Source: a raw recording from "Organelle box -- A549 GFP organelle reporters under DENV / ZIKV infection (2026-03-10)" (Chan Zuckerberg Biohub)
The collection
Live A549 human lung adenocarcinoma cells, each well carrying one GFP-tagged organelle marker (NPM1, H2BC21, ACTB, SLC3A2 or G3BP1), were imaged in 3D every 6 h on a spinning-disk confocal, in two uninfected wells, one dengue-infected well and one Zika-infected well per marker. This allows a marker to be compared across conditions.

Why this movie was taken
It is one of 16 fields from dengue well C5 with the G3BP1 reporter, not selected for what it shows; it may be uneventful. Left: GFP-G3BP1, a marker for stress granules, as a maximum projection that may not span the whole cell depth (gamma 0.7, fixed contrast; the brightest parts can saturate). Right: label-free phase, one plane. Scale 0.353 µm per pixel. Four frames, at 0, 6, 12 and 18 h after the first; filming began a few hours after virus addition, exact delay and dose not given. No channel reports which cells are infected. Cells may move, divide or detach unseen between frames. Bleaching, drift and focus are uncorrected. Fields of one well may overlap and are not independent replicates.

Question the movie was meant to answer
Does the distribution or brightness of G3BP1, or the cells' shape and number, change over 18 h in the dengue-exposed well, and if so in which cells and when, relative to uninfected and Zika wells?

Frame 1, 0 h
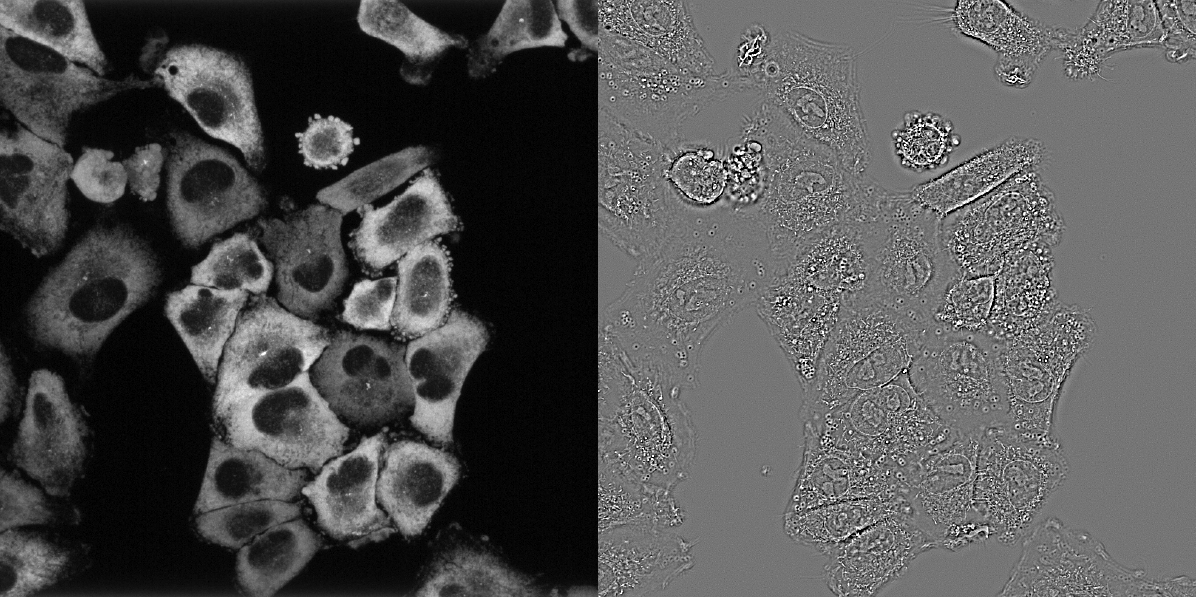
These A549 lung epithelial cells carry GFP-tagged G3BP1, an RNA-binding protein that is normally dispersed through the cytoplasm. When stress halts translation, usually through eIF2α phosphorylation, untranslated mRNA accumulates, and G3BP1 binds it and condenses into stress granules. Dengue replicates its RNA on ER membranes, and the double-stranded RNA it makes can activate PKR and push cells toward this response. In other work, however, dengue suppressed granules in hepatoma cells (PMC5225315), and its subgenomic RNA binds G3BP1 and blunts interferon-induced translation (PMC4081823). The experiment therefore asks whether G3BP1 condenses, stays dispersed or changes in abundance, and whether the cells survive.

At 0 h, a few hours after virus addition, most cells look unstressed. They lie flat in contacting islands, with G3BP1 smooth in the cytoplasm and largely excluded from nuclei. Several carry only a few tiny puncta, mostly beside the nucleus. Uninfected cells carry the same puncta, so they are probably a baseline feature of this reporter line, not an early sign of infection. Brightness differs between neighbours, probably reflecting reporter expression and cell thickness. Three cells have rounded up or shrunk, at least two of them with blebs; they may be dying, detaching or only loosely attached. So early, and without an infection marker, their state cannot be credited to dengue.

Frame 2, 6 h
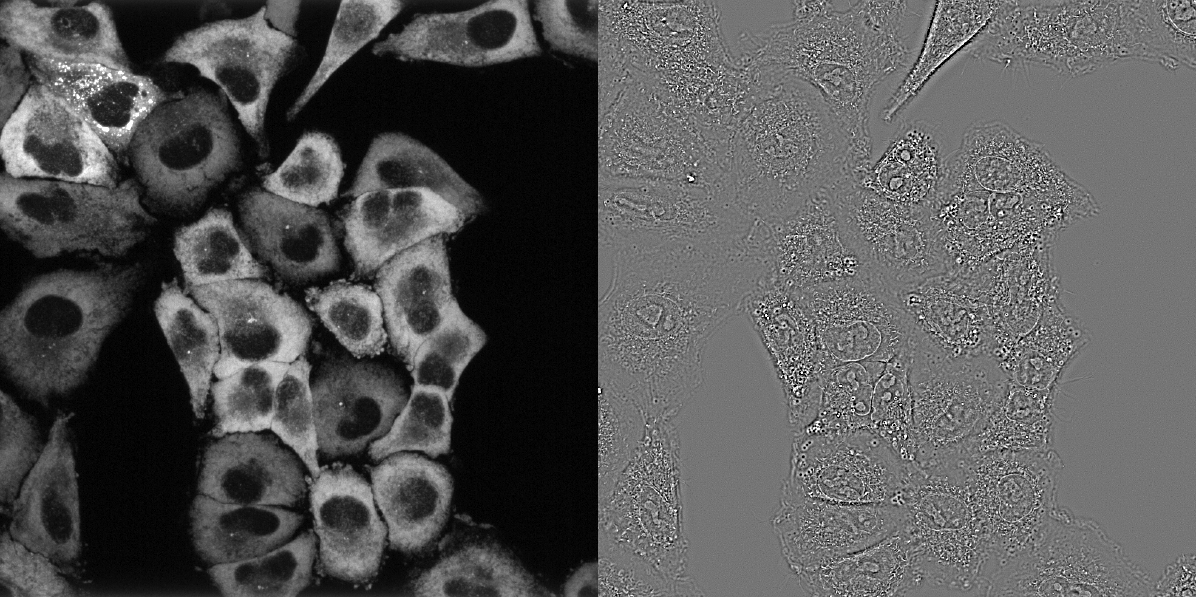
One cell near the upper-left edge now shows what looks like a full stress-granule response. Its G3BP1 is concentrated in roughly 40 to 60 bright foci, mostly about 1 µm across, scattered through the cytoplasm and crowded against the nucleus, while the cytoplasm between them is dimmer than in its bright neighbour. Probably its translation initiation has dropped and G3BP1 is condensing with the released mRNA. The cell remains flat and attached, so condensation here does not coincide with overt death.

Cells touching it keep smooth G3BP1, so the trigger seems to act within single cells. Dengue RNA sensed by PKR could be the cause. Sporadic stress or reporter aggregation could be too, but no cell in three uninfected fields looks like this at the same time, while a second field of the dengue well also has one. Elsewhere, the few small puncta beside nuclei are little changed.

The islands have rearranged, and the three rounded cells are no longer visible as such. Some may have detached, but a compact, attached cell now lies near where one was, so that one may have re-spread. Other cells whose margins were blebbed at 0 h now have smoother edges, so blebbing alone does not commit a cell to death.

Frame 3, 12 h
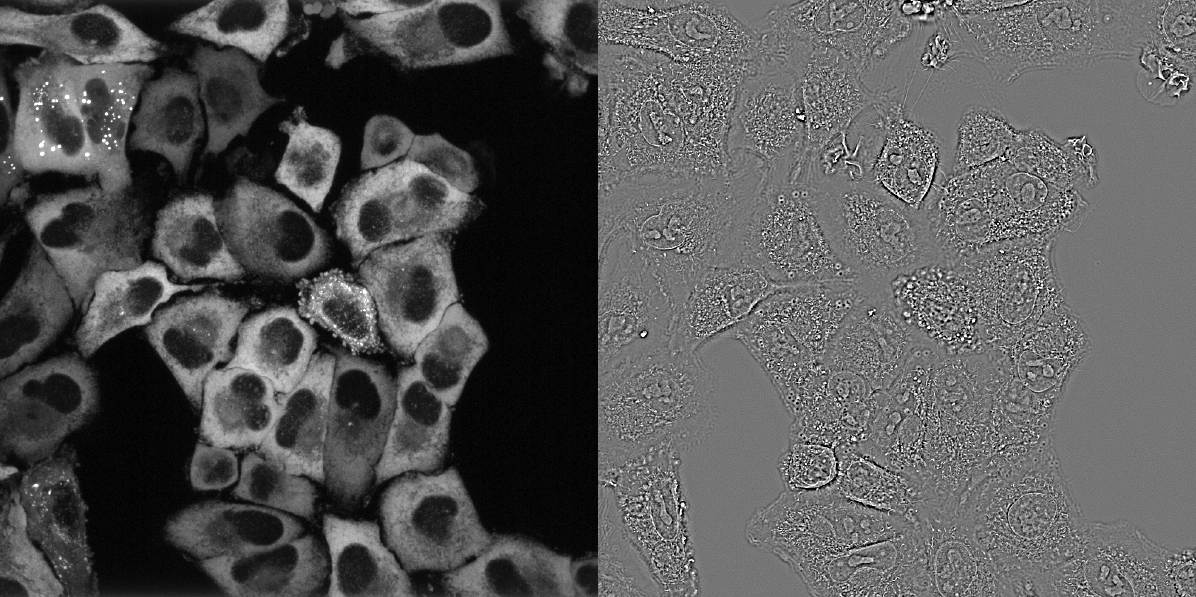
More cells have now condensed G3BP1, though at about five they remain a minority. In the upper-left island, round granules surround two nuclei with no clear border between them, so this may be one binucleate cell or two tightly joined cells. If this includes the 6 h responder, its granules have become fewer (about 20 to 30 around each nucleus), rounder and more discrete, as fusing condensates would, but six-hour gaps cannot exclude dissolution and re-formation. A cell at the left edge also has granules, and one at lower left, smooth at 6 h, has scattered smaller puncta.

The compact cell in the central island is different. At 6 h its margin was already blebbed while its G3BP1 was smooth; now it is packed with fine foci and its blebs are more prominent, though its footprint has hardly changed, at roughly 500 to 600 µm². Surface disturbance came before condensation here, which may reflect general damage instead of a simple translational stress response.

The cells are also still multiplying. Two small, equally dim cells share a border where one dim cell lay at 6 h, so they are probably new sisters, although the division itself fell between frames. New debris suggests some cells died, but most remain attached with diffuse G3BP1. The staggered onset would fit unequal dengue replication activating PKR. Background stress is a weaker explanation, because three uninfected fields still show only isolated puncta, whereas Zika-exposed cells by now also hold scattered foci.

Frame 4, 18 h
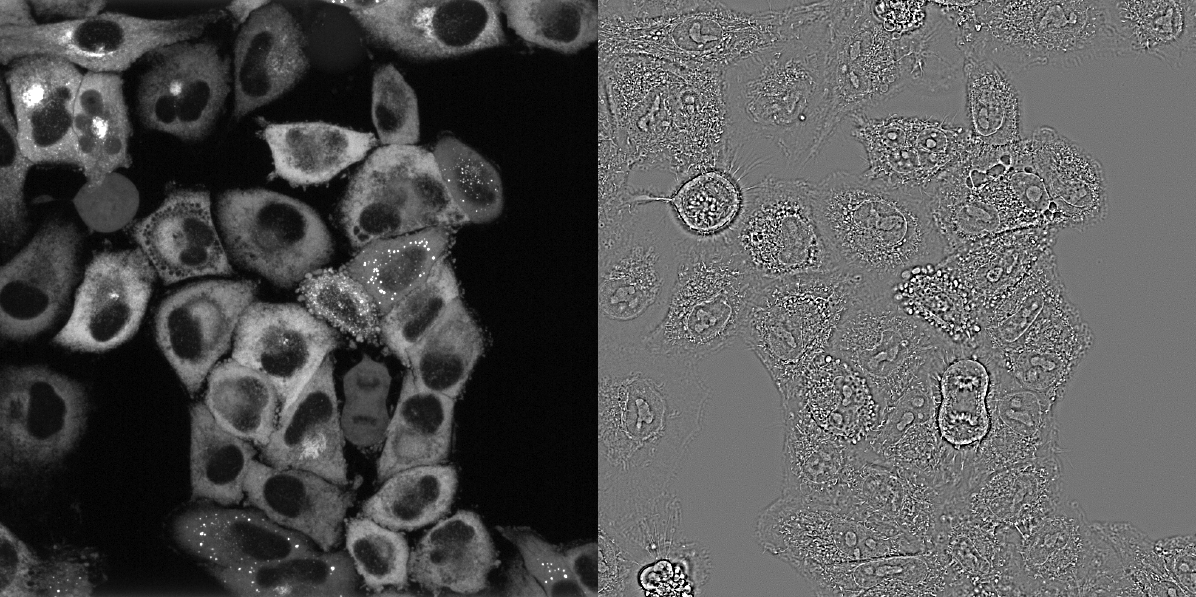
G3BP1 has reorganised in the upper-left responders: the scattered granules of 12 h are largely replaced by one dense cluster beside each nucleus, about 8 and 6 µm across. A clear border now separates two cells, making a single binucleate cell unlikely at 12 h. At least four other cells, smooth at 12 h, now also have a juxtanuclear cluster, compact in one and lacy or crescent-shaped in others, so visible scattered granules need not come first. Granules may have been drawn inward, or dissolved while reporter gathered in an aggresome or on ER membranes. The last is plausible because dengue and Zika concentrate ER into perinuclear replication compartments in other work (PMC10754076).

Scattered foci have appeared in new cells, including the one beside the compact blebbing cell, which is itself still attached. One of the two probable sisters from 12 h has foci while the other stays smooth. The fates differ too: where the lower-left cell with puncta lay at 12 h, there is now a contracted, blebbed, refractile cell with retraction fibres and a few foci. It is probably the same cell collapsing, so condensation is not always followed by survival.

One central cell is dividing, with separating chromosome sets; a rounded cell with retraction fibres, in which G3BP1 is no longer excluded from a nucleus, is probably also mitotic. Both have smooth, foci-free G3BP1. Another cell has many G3BP1-excluding vesicles, perhaps vacuoles or lipid droplets.

The response is spreading but uneven, and most cells remain attached. Three uninfected fields never show these patterns, another dengue field does, and a Zika field shows mainly scattered foci, so spreading infection is the likely explanation, although no marker identifies the infected cells.

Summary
G3BP1 is normally dispersed in the cytoplasm. When translation initiation stalls, exposed mRNA lets it condense into stress granules; dengue double-stranded RNA acting through PKR is one possible trigger. At 0 h, G3BP1 was mostly smooth, with a few tiny puncta that uninfected cells also carry, and three cells were rounded or shrunken. At 6 h, one attached cell held roughly 40 to 60 foci beside smooth neighbours. By 12 h, a touching pair at upper left held round granules, two cells at the left edge held foci, and a compact cell that had blebbed earlier was now full of fine ones. At 18 h, the upper-left pair had a dense cluster beside each nucleus instead. At least four other cells had juxtanuclear clusters, and scattered foci had appeared in the centre and along the lower edge. One cell was in late mitosis with smooth G3BP1. Most cells stayed attached, but one lower-left cell with foci at 12 h had probably contracted and collapsed by 18 h, so condensation was uneven from cell to cell and its outcome varied.

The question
The movie and its companion fields answer this largely for distribution. G3BP1 condensed in a minority of cells: one clear responder at 6 h, about five at 12 h and more at 18 h, when juxtanuclear clusters also appeared. Grouped foci rose at each step here and in a second field of the dengue well, but stayed few and did not rise in three fields from two uninfected wells. One Zika field had few at 6 h, then many scattered foci at 12 and 18 h, with clusters rarer. A virus-associated change is therefore well supported, but the wells are single, the fields few and infected cells unidentified. Mean reporter brightness over cell area fell about 13%, much as in uninfected fields (about 12%), so no dengue-specific change in abundance is shown; the Zika field fell about 25%. Cells rearranged, divided and occasionally collapsed. Cell cover rose from 44% to 55% of the field by 12 h and was 52% at 18 h, while uninfected fields kept filling; the second dengue field filled as well as they did, so no consistent loss is shown.

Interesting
1. Juxtanuclear clusters replaced scattered granules in the upper-left pair between 12 and 18 h, and appeared in other cells that had been smooth. G3BP1 might be gathering at viral replication membranes, as it colocalises with Zika double-stranded RNA in other work (PMC6613768), or in an aggresome. The change is clear; its cause is not. Staining for double-stranded RNA, NS3, TIA1, poly(A) RNA and vimentin, with cycloheximide to dissolve true stress granules, would separate these.

2. The two touching upper-left cells matched at both 12 and 18 h, whereas two probable sisters elsewhere differed at 18 h, one with foci and one smooth. The matched pair might be daughters of the 6 h responder, or that cell and the smooth neighbour it touched. I am unsure, because no division was seen in either case. Imaging every 10 minutes with a nuclear marker and a dengue reporter would test whether sisters share the response.

3. The late-mitotic cell kept smooth G3BP1 while interphase cells nearby held foci. It may simply be uninfected, or mitosis may disfavour granules. One clear case is weak evidence; arsenite on synchronised, uninfected cells would test suppression.

